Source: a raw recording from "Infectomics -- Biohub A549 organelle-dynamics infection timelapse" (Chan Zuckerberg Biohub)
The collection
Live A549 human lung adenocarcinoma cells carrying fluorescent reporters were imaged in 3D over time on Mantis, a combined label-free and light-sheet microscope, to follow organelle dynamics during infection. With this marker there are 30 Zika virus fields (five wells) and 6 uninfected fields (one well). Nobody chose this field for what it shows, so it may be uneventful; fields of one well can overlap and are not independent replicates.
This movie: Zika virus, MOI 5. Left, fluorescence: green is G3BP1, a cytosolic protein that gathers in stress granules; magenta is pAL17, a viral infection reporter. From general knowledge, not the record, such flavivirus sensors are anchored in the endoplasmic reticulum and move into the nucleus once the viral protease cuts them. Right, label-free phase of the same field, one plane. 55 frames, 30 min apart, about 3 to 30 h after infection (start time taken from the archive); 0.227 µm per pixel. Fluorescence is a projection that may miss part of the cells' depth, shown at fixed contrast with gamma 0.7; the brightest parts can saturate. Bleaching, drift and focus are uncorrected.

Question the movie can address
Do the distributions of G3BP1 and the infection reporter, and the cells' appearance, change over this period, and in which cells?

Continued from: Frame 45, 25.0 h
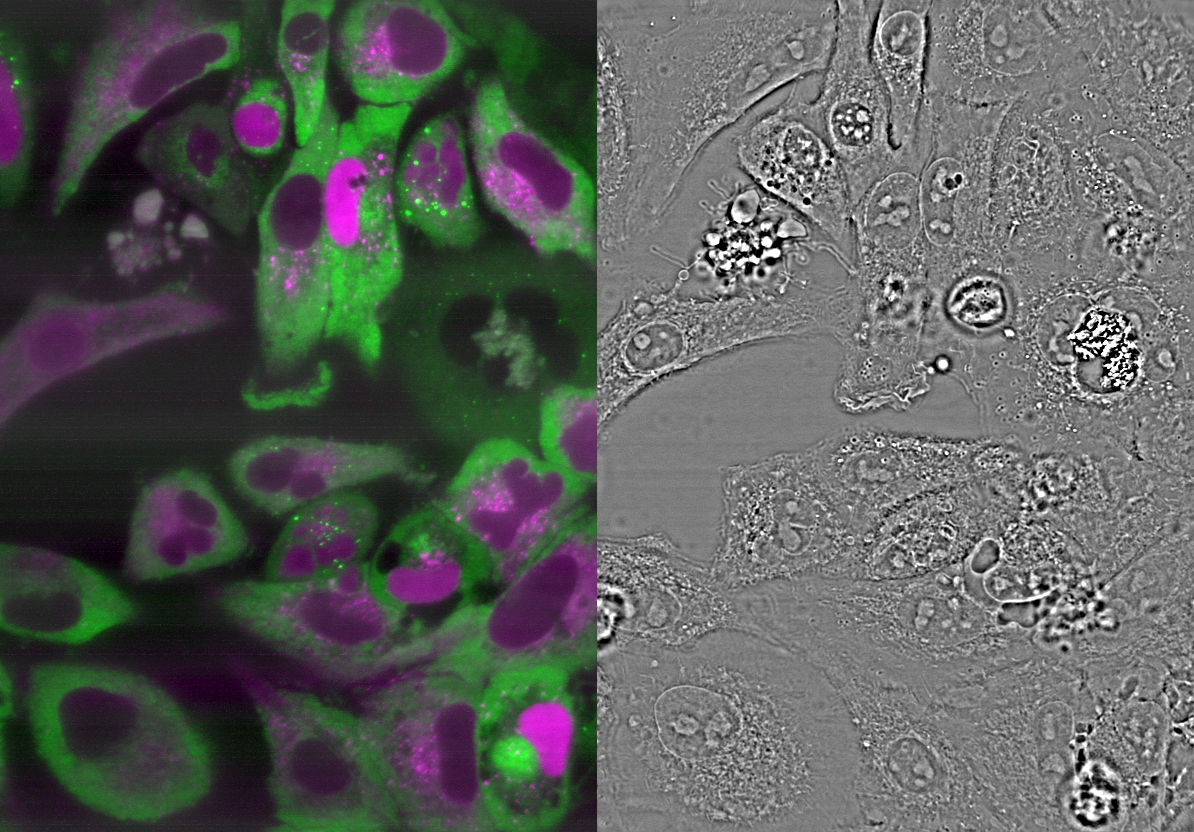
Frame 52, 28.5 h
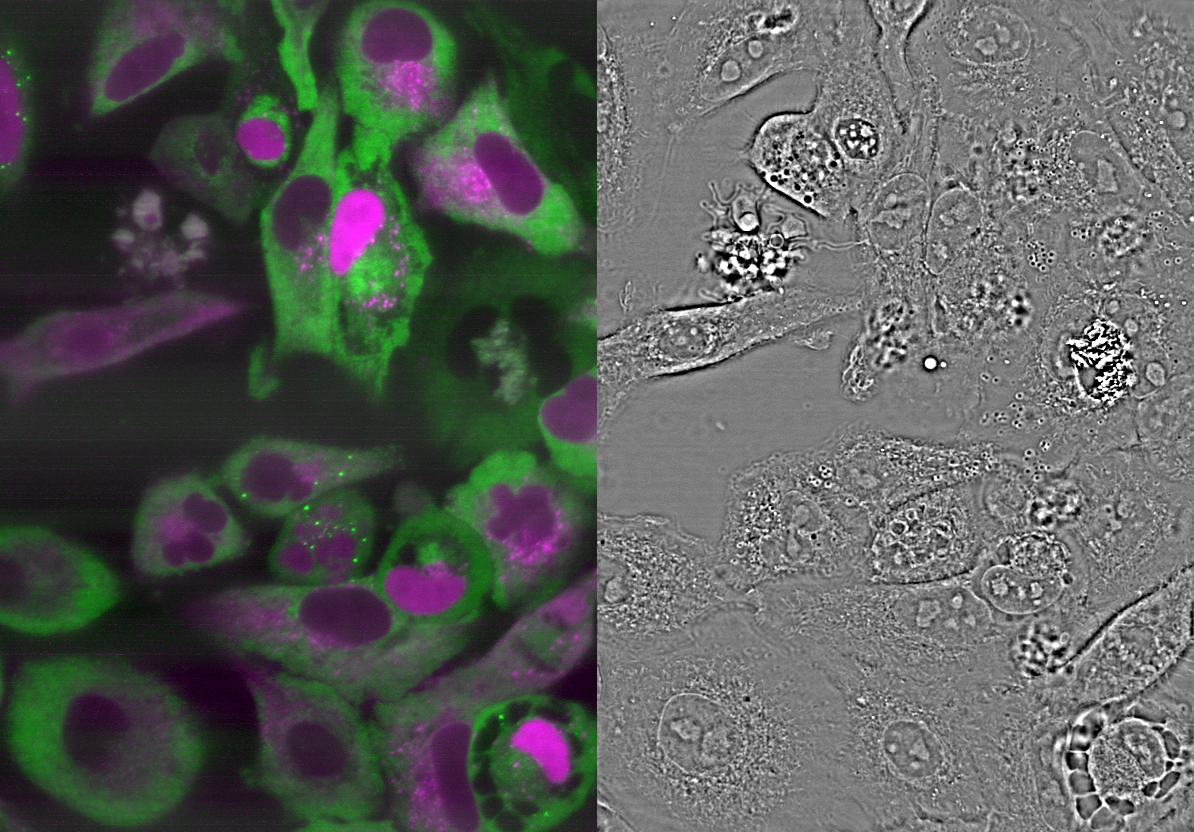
The advancing cell with a pAL17-filled nucleus now enters the same altered state as other filled cells. Its nuclear indentation smooths out, a G3BP1-rich patch appears beside the nucleus by 26.0 h, and spaces excluding G3BP1 open through its outer cytoplasm from 27.0 h. Nuclear sensor therefore comes first here; the later changes fit viral remodelling of ER membranes, though neither reporter marks those membranes.

At the lower edge, large vacuoles surround the filled cell from about 25.5 h. Its compact G3BP1 ball stays bright until 27.5 h, then loses more than half its signal within half an hour, leaving a paler round zone of similar size while the nucleus stays filled and a few small foci dot the outer cytoplasm. Such sudden release favours a reversible condensate over a steadily expanding compartment; a shift in depth seems less likely because the nucleus is unchanged.

The surviving upper sister keeps its foci to 26.5 h, is a spiky, shrunken body by 27.0 h and breaks down by 28.0 h, probably by apoptosis. Both sisters' prolonged stress thus ended in death.

Nearby, a cell with a pAL17-dim nucleus loses its nuclear boundary by 28.0-28.5 h and spreads in phase as a sharply edged body, so division continues late.

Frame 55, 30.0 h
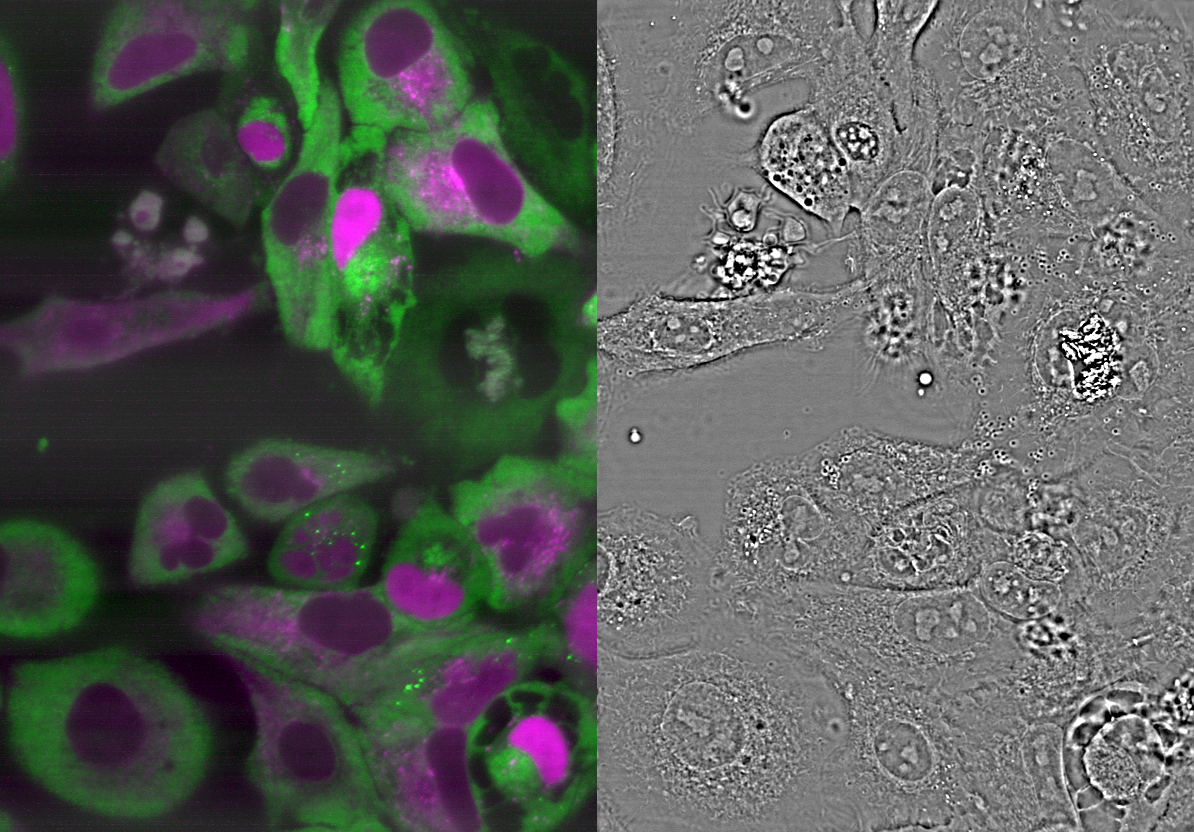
The advancing cell's altered state deepens, but it survives the interval. The spaces excluding G3BP1 widen until its outer cytoplasm is reduced to thin strands by 29.5-30.0 h, while its G3BP1 patch tightens beside the still-filled nucleus. Swelling membranes, probably ER, may be squeezing cytosol inward, though local recruitment of G3BP1 would look similar.

At the lower edge, the pale zone in the nuclear concavity regains G3BP1 gradually, to roughly half its earlier peak by 30.0 h, so its loss was at least partly reversible. In the lower-colony filled cell, by contrast, the spaces shrink while the nucleus stays bright; vacuolation can therefore partly reverse without loss of nuclear sensor. The late mitosis beside the lower vacuolated cell has given two cells with re-formed nuclei by 29.0 h, and small G3BP1 foci appear in or next to one of them by 29.5-30.0 h.

The elongated neighbour withdraws its gap-facing lobe by 29.0 h. Many cells still keep pAL17-dim nuclei and diffuse G3BP1, so the field ends with a mixed response: probable viral protease activity in a minority, and stress foci that only partly overlap with it.

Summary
In these cells, pAL17 should report viral protease activity by moving from ER membranes into the nucleus, while G3BP1 reports stress by condensing into foci when translation stalls. From 3 to about 9.5 h most cells moved and divided, with pAL17 beside nuclei and G3BP1 largely diffuse. The earliest infection signal was in an undivided cell at the lower edge, whose nuclear pAL17 rose smoothly from about 6.5 h and had tripled by 12.5 h. By 12-15 h a minority of nuclei, roughly a quarter, were clearly raised, including both probable daughters of the gap cell. G3BP1 foci became clear in one lower-colony cell at 10.5 h and in two upper sisters by 11.5 h. The gap cell's daughters filled, then formed foci, and died at 17.5 and 18.0 h. Other filled cells developed a perinuclear G3BP1 patch, from about 16 h, and G3BP1-excluding spaces; some died at 21-23.5 h, while others survived to 30 h. The stressed upper sisters, with moderately raised nuclear pAL17, died at 23.5 and 27-28 h. Many neighbours kept pAL17-dim nuclei and diffuse G3BP1, and divisions continued to about 28.5 h.

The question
The movie answers this largely. Both distributions and cell appearance change, but in subsets of cells. Nuclear pAL17 filling begins in one cell by 7.5-8.5 h, is widespread at 12.5-15 h and remains strong in survivors at 30.0 h; foci show at 12.5, 19.0 and 30.0 h; vacuolation with a compact G3BP1 patch is clearest at 26-30 h. The two responses overlap incompletely: some cells fill first and then form foci, foci in others accompany modest filling, and a few form foci with dim nuclei, one of which carries too little reporter to judge. Mitosis (8.5 h) mixes the reporter, so filling without division is the best evidence for cleavage. Three uninfected fields from one well, sampled over the same hours, show dividing cells and many lobed nuclei but no comparably filled nuclei, clear scattered foci or vacuolated cells with a G3BP1 ball, whereas a second infected well shows all of these. Attribution to Zika is therefore well supported, though there is no independent viral stain. A similar sensor became nuclear in A549 cells from 8 to 9.5 h (PMC5850402). Saturation, projection, bleaching and uneven reporter levels limit comparison.

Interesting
1. *A perinuclear G3BP1 body.* Filled cells gather G3BP1 beside, or in a hollow of, the nucleus; one such ball lost more than half its signal within half an hour at 28.0 h and regained part by 30.0 h. It could be recruitment to replication sites, where G3BP1 has been found in Zika-infected cells (PMC6613768), or cytosol squeezed by swollen membranes. The pattern is fairly certain, the cause is not. Staining double-stranded RNA, NS3 and ER, alongside an inert cytosolic reporter, would separate these.

2. *Long-lived foci with only modest nuclear sensor.* The lower-colony cell kept foci from 10.5 to 30.0 h and survived, whereas the upper sisters died. Its nuclear pAL17 rose by roughly half around foci onset and later fell back. This could be infection in which viral translation is held down, or stress unrelated to virus. I am moderately sure it is one cell. Puromycin labelling, viral RNA FISH and PKR inhibition would test it.

3. *Related cells may share fates.* The upper sisters formed foci within half an hour of each other and died four hours apart. The gap cell's two probable daughters both filled, formed foci and died within about half an hour of each other. Inherited viral load or stress could explain this; confidence is low to moderate with two pairs. Lineage tracking across all infected and uninfected fields would test it.

